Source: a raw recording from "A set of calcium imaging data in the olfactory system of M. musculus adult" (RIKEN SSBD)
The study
Two-photon GCaMP imaging in living adult mice, from sensory neurons to mitral/tufted cells, comparing activity across nasal airflow patterns and odors at several dilutions.

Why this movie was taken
It is one of many recordings, here the odor valeraldehyde at 1:10000 with continuous nasal airflow; a companion uses periodic airflow, one artificial sniff per 0.6 s. Odor, dilution and airflow are inferred from file labels; the odor itself may be pulsed. The signal is from olfactory bulb mitral/tufted cells, thought to be dendrites in glomeruli (inferred); GCaMP variant not recorded. Both panels show the same 509 x 24 µm strip, 0.66 µm per pixel. Top, gray: fluorescence, lightly smoothed. Bottom: dF/F against the mean of 41-46 s, 4 µm blur: black no change, red +30%, yellow +80%, white +150% or more, blue -25%, cyan -50%. 188 frames, each the mean of 3 scans, 0.106 s apart, cover 41.0 to 60.8 s of a 315 s recording. Stimulus times are not recorded; first of six odor onsets is inferred at about 48 s. No motion or bleaching correction; detector offset not subtracted. It was not chosen for its content and may be uneventful.

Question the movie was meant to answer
Does mitral/tufted fluorescence change around odor presentation under continuous airflow, and if so where, when and in which direction?

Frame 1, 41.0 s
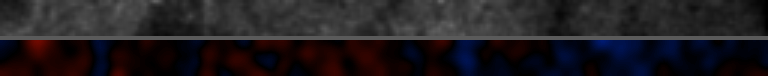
Mitral and tufted cells, the output neurons of the olfactory bulb, are near rest here. Each usually sends one apical dendrite into a single glomerulus, where axons of sensory neurons sharing one odorant receptor release glutamate onto its tuft. Periglomerular and short-axon cells shape that input through inhibition, so an odor can excite some glomeruli and suppress others. GCaMP brightens as calcium enters through voltage-gated channels and NMDA receptors, reporting dendritic activity with a lag; a drop below baseline needs ongoing activity to silence.

The strip shows mottled, diffuse fluorescence without clear cell bodies, fitting dendritic neuropil that probably spans several glomeruli. The darker gaps may be glomerular borders or blood vessels.

Valeraldehyde, an aldehyde, will test which of these dendrites respond at 1:10000. In other work, sensory neurons also respond to airflow itself, and sniffing paces mitral/tufted firing; steady flow should remove most of that rhythm, leaving odor to act on a more tonic input.

Now, about 7 s before the inferred onset, calcium differs from the baseline mean only in small, weak patches, slightly raised along one half and slightly lowered toward the other end. Spontaneous activity could contribute, but photon noise or slight tissue movement would look similar in one frame.

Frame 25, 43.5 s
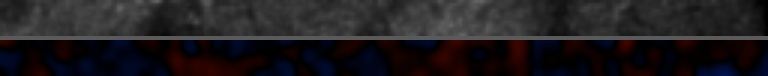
Mitral/tufted dendrites fluctuate group by group before the inferred odor onset, each group probably belonging to one glomerulus. Just past mid-strip, a patch about 70 µm wide was weakly raised at 41.4 s, fell slightly below its mean by 42.3 s, rose to roughly 12% above it at 42.7 s and was back by 43.0 s. Its glomerulus-like width and sharp edge beside a darker gap argue against photon noise alone. The far-end group, beyond that gap, and the opposite-end group rose on their own at 41.5-41.6 s, by about 8% and 6%.

Dendrites sharing a glomerulus receive common glutamate input and, in other work, are coupled by gap junctions and glutamate spillover, so they can depolarize together. Spontaneous bursts, or sensory neurons responding to airflow, could drive this. The weaker far-end rise at 42.7 s could reflect shared input; a focus shift is less likely, because the texture stays in place.

The earlier raised-and-lowered halves did not persist. Any odor response must outlast or exceed these transients.

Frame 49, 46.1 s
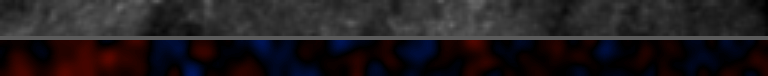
Mitral/tufted dendrites are still active before the inferred odor onset, and neighbouring groups fluctuate separately. The opposite-end group, about 100 µm of which lies in the strip before a wide dark gap, is slightly raised at 43.9-44.1 and 44.4 s, about 6% low at 44.8-44.9 s and about 8% high at 45.1 s. The far-end group is about 5% low until 44.1 s, then 3-6% high from 44.4 to 44.9 s. At 44.4 s both end groups are raised, while the two between them, near-mid and just past mid-strip, are 4-7% low. By 45.7 s the dip is mostly in the group just past mid-strip, and it is gone by 46.1 s.

Opposite signs meeting at anatomical borders, with each group changing as a unit, suggest several glomeruli, each with its own drive, and make photon noise or a focus shift of the whole strip weak explanations. Spontaneous or airflow-driven bursts are the likely source. Because the baseline averages over this activity, the dips may be lulls between bursts and need not mean inhibition. All group averages stay within roughly 10% of baseline, and none is sustained like an odor response.

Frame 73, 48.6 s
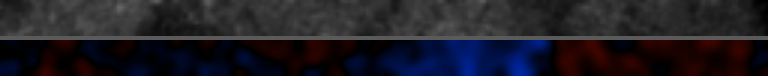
Mitral/tufted dendrites keep fluctuating by glomerulus-sized group, with no clear valeraldehyde response by 48.6 s, about 0.6 s after the inferred onset. The group just past mid-strip is now about 8% below its mean while its neighbour across the dark gap is weakly raised, but the same pairing appeared at 47.4 s, before onset, and was reversed at 47.8 s. The dip therefore cannot be read as odor-evoked inhibition. Nor do the two groups simply oppose each other, since both rose by about 5% at 46.9 s, so separate bursts and lulls explain them better than mutual inhibition.

The two groups toward the other end were lowered together by 3-8% at 47.7-48.2 s, starting before onset, and were near baseline by 48.6 s. Most of the strip also dipped slightly at 46.5 s, so some input may be shared, but otherwise the groups hardly rise and fall together. With the texture staying in place, tissue movement explains little of this.

Odor may not yet have reached the epithelium; sensory transduction and GCaMP's lag would add further delay.

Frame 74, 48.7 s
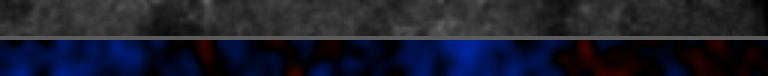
Mitral/tufted dendrites still show no recognisable valeraldehyde response in this 0.1 s step. The group at the end opposite the far-end group, about 95 µm wide and bounded by a dark gap, goes from near its mean to roughly 7% below it. The group just past mid-strip stays about 8% low, and its neighbour across the gap is now close to its mean.

The new dip is small. When firing stops, calcium must be cleared and GCaMP must release it, which in other work usually takes a few hundred milliseconds, so a drop of this size in 0.1 s could be the start of a lull, with photon noise adding to it. The dip matches those this group showed at 47.7 and 48.1 s, so odor-evoked inhibition would need it to deepen or persist.

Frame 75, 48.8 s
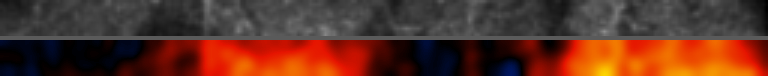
Two groups of mitral/tufted dendrites brighten abruptly and together, the first change large enough to suggest a valeraldehyde response. Within 0.1 s, and about 0.8 s after the inferred onset, the far-end group goes from near its mean to nearly 50% above it on average. The group on the near side of mid-strip reaches about 35%. Both far exceed the earlier group swings of about 10% and largely stop at glomerular-looking borders.

The group between them and the one at the opposite end only return toward baseline, so their dips did not persist and give no support for odor-evoked inhibition. Such selectivity fits sensory axons driving glutamate release onto only some tufts, followed by dendritic calcium entry. The near-simultaneous rise suggests a shared trigger, probably odor arrival.

Scattered light from the bright groups probably accounts for the small lift in the dark gaps, and tissue movement cannot easily produce these large, separated rises. A spontaneous burst remains possible until they persist or recur with odor.

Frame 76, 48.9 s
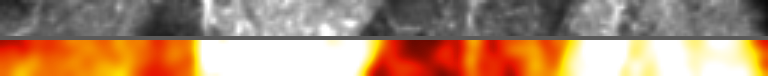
Mitral/tufted dendrites now respond strongly enough that odor-evoked excitation is the best explanation. Within 0.1 s, the group on the near side of mid-strip and most of the far-end group climb to 150% or more above their means, where the scale saturates and hides further growth. Glutamate from converging sensory axons is probably depolarizing these tufts and opening calcium channels.

The group at the opposite end joins one frame later, rising from near baseline to about 50-70%. A weaker rise in the dark gap beside it argues against simple light spill from its bright neighbour. Its receptor may bind valeraldehyde less well, so its input may build more slowly, or inhibition may restrain it.

The group just past mid-strip rises only about 20-45%, so scattered light may contribute. My earlier reading that only some tufts were driven was premature: they differ mainly in strength and timing. Texture stays in place, making movement unlikely; recurrence must still confirm odor as the cause.

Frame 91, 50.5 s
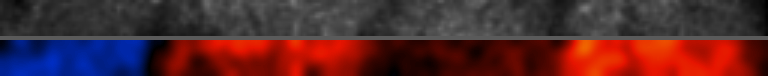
Mitral/tufted dendrites respond in two waves about 0.6 s apart, then shut down quickly, as expected if the odor pulse ends or inhibition overtakes the input. All four groups peak at 49.0-49.1 s, dim together at 49.4 s and peak again at 49.6-49.7 s. The opposite-end group shows this best, going from nearly 90% above its mean to 20% and back to 90%; the near-mid and far-end groups, mostly at or beyond the scale's limit, dim only partly. A dip shared by all groups suggests that odor concentration or bulb-wide inhibition fluctuated; in rats continuous nasal airflow evoked no slow bulbar rhythm [PMC3027679].

The group just past mid-strip reaches about 80% at 49.1 s, brightest along an interior strand. It is nearly at baseline by 50.4 s, while its bright neighbours are still 30-40% up, so most of its rise is its own; I leaned too far toward scattered light.

The near-mid and far-end groups fall to about 20-30% by 50.5 s, as calcium is cleared and GCaMP releases it. The opposite-end group crosses its mean at 50.1 s and lies about 15% below it at 50.3-50.5 s, roughly twice as deep as any of its pre-odor dips. Its input may have lapsed, or periglomerular or granule-cell inhibition, or potassium currents, may be silencing it.

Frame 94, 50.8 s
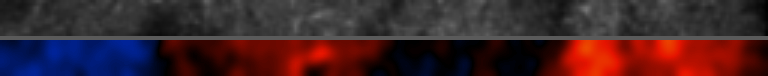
Mitral/tufted dendrites continue to recover, but each group does so at its own pace, which points to different remaining inputs as well as indicator decay. The near-mid group declines steadily from about 18% to 13% above its mean, as expected when firing has slowed and calcium is being pumped out. A narrow interior strand and an adjoining spot stay brighter, perhaps one dendrite with more residual calcium or drive. The group just past mid-strip returns to baseline.

The far-end group eases only slightly, from about 33% to 25% above its mean, after briefly stalling at 50.6 s. Slower sensory input decay or weaker inhibition could sustain it, since an indicator still emptying on its own would not stall.

The opposite-end group stays about 11-16% below its mean in every frame, now for roughly 0.6 s. Its sharp border, and a depth about twice that of any pre-odor dip in this group, favour suppression after excitation over an ordinary lull. Inhibition, potassium currents or loss of its background input could each do this.

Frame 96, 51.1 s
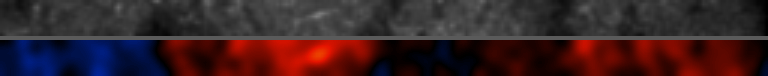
The mitral/tufted groups now change in opposite directions, so separate inputs, and not one shared calcium decay, are shaping the aftermath. The near-mid group's steady decline, which I read as calcium being pumped out, reverses: it climbs from about 13% to 18% above its mean. Renewed calcium entry is needed for that, probably from another burst of sensory glutamate or release from inhibition. Its interior spot stays brightest, near 40%, and stands out as a thin, oblique process, probably a dendrite. A slight focus shift could sharpen the process, but explains the group-wide rise less well.

The far-end group meanwhile falls from about 25% to 12%, so whatever sustained it is now fading. The group just past mid-strip stays near baseline.

The opposite-end group has eased to about 8% below its mean, some 0.9 s after it crossed baseline. It is recovering slowly, at a depth no longer beyond its pre-odor lulls, so its suppression after excitation appears to be lifting. The near-mid rebound is small enough to be spontaneous.

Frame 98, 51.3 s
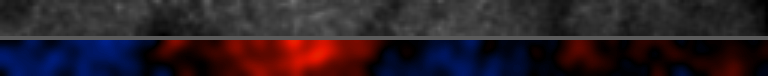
The far-end mitral/tufted group has now nearly finished recovering, about 2.5 s after the response began. It falls from roughly 12% to within about 3% of its mean in 0.2 s, leaving only patches raised. Its extra drive has probably ended, letting pumps and exchangers clear the remaining calcium.

The near-mid group holds at about 16-18%, so its rebound was more than a one-frame flicker and some calcium entry probably continues there. Its oblique process loses contrast while the surrounding neuropil stays raised, so that process either lost calcium or slipped slightly out of focus.

The group just past mid-strip slides from baseline to about 4% below, still within its pre-odor range. The opposite-end group remains about 8-10% below, and has now been under its mean for roughly 1.2 s. That is longer than its pre-odor dips and fits slow release from suppression after excitation. Because near-mid stays high while two other groups fall, a strip-wide focus change is unlikely.

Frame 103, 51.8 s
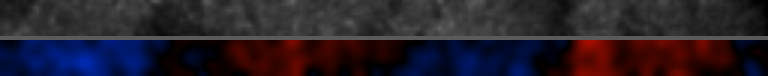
The mitral/tufted groups are returning to independent, moderate fluctuations, with no second response comparable to the one at 48.8 s. The near-mid group holds about 13-16% above its mean through 51.7 s, then drops to roughly 6% by 51.8 s, as if its extra input has lapsed. The far-end group settles near its mean by 51.5 s, then climbs to about 9%. This rise after recovery needs fresh calcium entry, probably from a new burst of sensory input, but it stays close to pre-odor swings.

The opposite-end group briefly reaches its mean at 51.5 s, then slides back to about 10% below over 0.3 s. A short burst followed by calcium clearance would fit that pace. It had been low without a break for about 1.3 s; from here its suppression is at most partial, and a lull between bursts would look the same. The group just past mid-strip dips to about 10% below at 51.5 s, slightly beyond its pre-odor lulls, and partly recovers.

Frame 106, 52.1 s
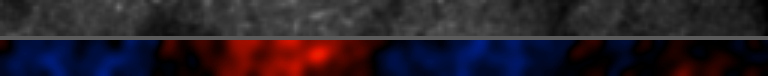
The near-mid mitral/tufted group is taking in calcium again, while its neighbours fade or stay low, so local bursts still outlast the large response. It sits about 4% above its mean at 51.9 s, then climbs over two frames to about 15% by 52.1 s, more than its pre-odor bursts reached. The oblique process seen at 51.1 s stands out again, with its spot near 30%. Its return along with the group-wide rise suggests a dendrite sharing the tuft's input, probably another burst of sensory glutamate, although focus could sharpen it.

The far-end group's rebound fades from about 9% to near its mean by 52.0 s, so that extra drive was brief. The opposite-end group reaches its mean by 52.0 s, then slips to about 6% below. This second return fits intermittent input better than unbroken suppression. The group just past mid-strip stays about 5% below. The near-mid burst, about 1 s after its previous rise, may be after-activity in a strongly driven glomerulus, but a direct odor cause is unproven.

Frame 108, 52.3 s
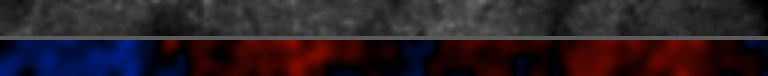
Two neighbouring mitral/tufted groups brighten together, so the aftermath still includes input shared by some glomeruli but not all. By 52.2 s the group just past mid-strip goes from about 6% below its mean to 2% above, and the far-end group from near its mean to about 8% above. Both hold at 52.3 s. A quick rise suits calcium entry, probably from a shared burst of sensory glutamate. However, the dark gap between them also lifts and the texture just past mid-strip changes slightly, so a local focus shift is an alternative, and two independent bursts could coincide.

The near-mid group keeps most of its gain at 52.2 s, then eases to about 8%. Its oblique process dims with it, as expected if their common drive is lapsing. The opposite-end group stays roughly 8-9% below its mean, so the lift is not strip-wide; reduced input or partial inhibition could keep it low. None of these changes looks like a second odor response.

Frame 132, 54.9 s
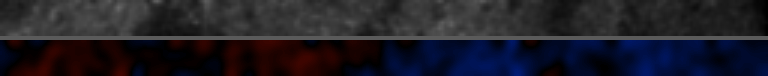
The near-mid mitral/tufted group keeps bursting about once per second with declining strength, while the others show smaller bursts and lulls and no second valeraldehyde response appears by 54.9 s. After its burst at 52.1 s, near-mid falls to its mean at 52.6-52.8 s, peaks at about 14% at 53.2 s, returns to baseline at 53.6 s, reaches 10% at 54.0 s, dips to about 6% below at 54.4 s and is weakly raised at 54.9 s. Each rise needs new calcium entry, brightest along its strand. Intermittent sensory glutamate, or intrinsic rebound bursting within a recently driven tuft, could pace it, but so few cycles do not prove a rhythm. Movement is unlikely, since neighbouring groups do not follow.

The far-end group peaks at about 11% at 52.4 s, then alternates between roughly 5% above and 5% below its mean, and ends about 5% low. The group just past mid-strip stays mostly a few percent low.

The opposite-end group stays lowered, reaching 11-12% below its mean at 53.4-53.5 and 54.2 s. It touches its mean only at 54.5 s and rises slightly above it at 54.9 s. A shallow loss of input or partial inhibition may persist, though repeated lulls would look the same.

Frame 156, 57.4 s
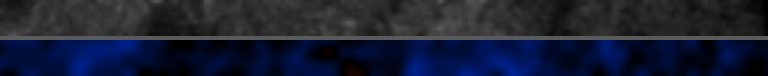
The mitral/tufted groups' bursts weaken and the whole strip settles slightly lower, still with no second valeraldehyde response. The far-end group gives one last clear burst, about 6% above its mean at 55.1 s, and the opposite-end group is slightly raised from 54.9 to 55.5 s. The near-mid group's last rise reaches only about 3% at 55.7 s. By 57.0 s every group sits about 5-8% below its mean.

Because the baseline averages over pre-odor bursts, a pause in bursting followed by calcium clearance would lower the level. Sensory adaptation or lingering bulbar inhibition could reduce the drive. A dimming so similar in all groups also suits slow bleaching; a large focus drift is unlikely because the texture stays in place and equally sharp.

The opposite-end group drops again to about 9% below its mean at 55.7 s and stays mostly 5-10% low, so its return at 54.9 s was temporary. Lulls recurring this late are shallower than its dip just after the response, which therefore still stands out.

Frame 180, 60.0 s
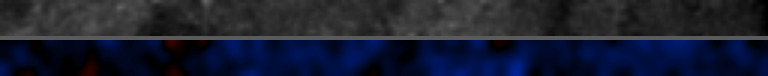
The mitral/tufted groups fluctuate about a level roughly 5% below their means, with no second valeraldehyde response by 60.0 s, about 12 s after the inferred onset. The near-mid group, earlier the most restless, stays 0-8% low with only small changes, and the far-end group is similarly subdued, touching its mean only at 57.7-57.9 s. These two responded most strongly, so their sensory input may have adapted or lingering inhibition may be damping their bursts.

The other two groups remain as variable as before odor. The group just past mid-strip falls to 10-12% below its mean at 57.5-57.7 s, its deepest lull so far, then rises slightly above it at 58.2 and 58.9 s, probably in small bursts of sensory glutamate.

The opposite-end group swings from about 10% low at 58.3-58.4 s to near its mean at 58.6 s, falls again to about 10% low at 59.4 and 59.8 s and is nearly back at 60.0 s. It still has intermittent input. The common 5% dimming, similar in all groups, could be slow bleaching; unchanged texture makes focus drift a weaker explanation.

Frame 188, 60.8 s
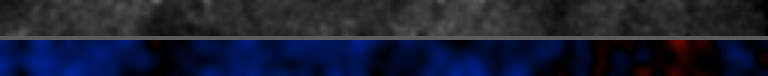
The mitral/tufted groups end the clip without a second valeraldehyde response. The near-mid group stays about 5-9% below its mean for most of this time, so its bursts remain weak. The opposite-end group slips from near its mean to about 10% below by 60.7 s, probably another lull. Slow bleaching could contribute to the dim level common to all groups.

The group just past mid-strip rises slightly above its mean at 60.1-60.2 s and is about 5% low by 60.3 s, a change small enough for a weak burst or noise. The far-end group's patchy rise at 60.8 s cannot be tested because the clip ends.

Overall, continuous airflow did not prevent a strong, transient excitation beginning at 48.8 s, largest in the near-mid and far-end groups. The companion recording of the same field under periodic airflow shows the same groups responding at the same time, which makes odor the likely cause. The opposite-end dip that followed was about twice as deep as that group's pre-odor lulls, so a decrease after excitation is supported, although synaptic inhibition as its mechanism is unproven.

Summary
Mitral and tufted cells relay odor information from the olfactory bulb. Sensory axons release glutamate onto their dendritic tufts, local interneurons inhibit them, and GCaMP reports the resulting calcium with a lag. The strip probably spans four glomerulus-sized dendritic groups.

From 41.0 to 48.7 s, these groups showed separate bursts and lulls, within about 10% of their means. At 48.8 s the near-mid and far-end groups brightened abruptly, reaching about 150% or more by 48.9 s, when the opposite-end group and the one just past mid-strip joined. All four responded in two waves, peaking at 49.0-49.1 and 49.6-49.7 s with a shared dip at 49.4 s. The opposite-end group reached about 90% and the group just past mid-strip about 80%. The strongest responses fell to about 20-30% by 50.5 s, as calcium was probably cleared after drive ended.

Recovery then diverged. The opposite-end group fell about 15% below its mean at 50.3-50.5 s, while the near-mid group burst roughly once per second until about 54 s. From 57.0 s all groups fluctuated about a level roughly 5% low.

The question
The movie answers it largely. Fluorescence clearly changes under continuous airflow: a large excitation begins at 48.8 s, about 0.8 s after the inferred odor onset, and lasts about 1.2 s at high level. It is strongest in the near-mid and far-end groups and weaker in the other two. The frame at 48.7 s shows no such response, so the onset is sharp, and pre-odor swings were far smaller.

Odor is the likely cause. The companion recording of the same field under periodic airflow shows the same strong and weak groups, the same onset at 48.8 s and the same one-frame delay, although stimulus times are unrecorded in both. A decrease also follows in the opposite-end group: below its mean from 50.1 to about 51.4 s, twice as deep at first as any of its pre-odor dips, and present in the companion too. Whether inhibition causes it is not shown.

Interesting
1. The opposite-end group rose one frame after the strongest groups, then fell about 15% below its mean. Weaker receptor input followed by interneuron inhibition could produce this; potassium currents or loss of background input could produce the dip too. Confidence is good for the dip and moderate for the delay, and low for inhibition. Faster line scans and local GABA-receptor block would test both.

2. The response came in two waves about 0.6 s apart despite continuous airflow, matching the interval between waves in the periodic companion. Odor concentration may have fluctuated with delivery, or feedback inhibition may have cut the response briefly in all groups. Confidence is high for the waves and low for their cause. Measuring odor concentration at the nostril and imaging sensory axons would separate these.

3. Neighbouring groups burst separately before odor, each group changing as a unit, which suggests drive specific to each glomerulus. The companion instead shows larger swings in all groups at every artificial sniff, so steady flow removed the common rhythm, as continuous flow does in rats [PMC3027679]. Confidence is high that the groups differ and moderate for sensory drive as the source. Stopping the airflow and imaging sensory axons would test it.

4. After about 56 s, fluctuations shrank by about a third in the two most strongly driven groups but little in the others. Sensory adaptation or lingering inhibition could explain that; the common 5% dimming may be bleaching. Confidence is low. Blank trials and a reference label would help.

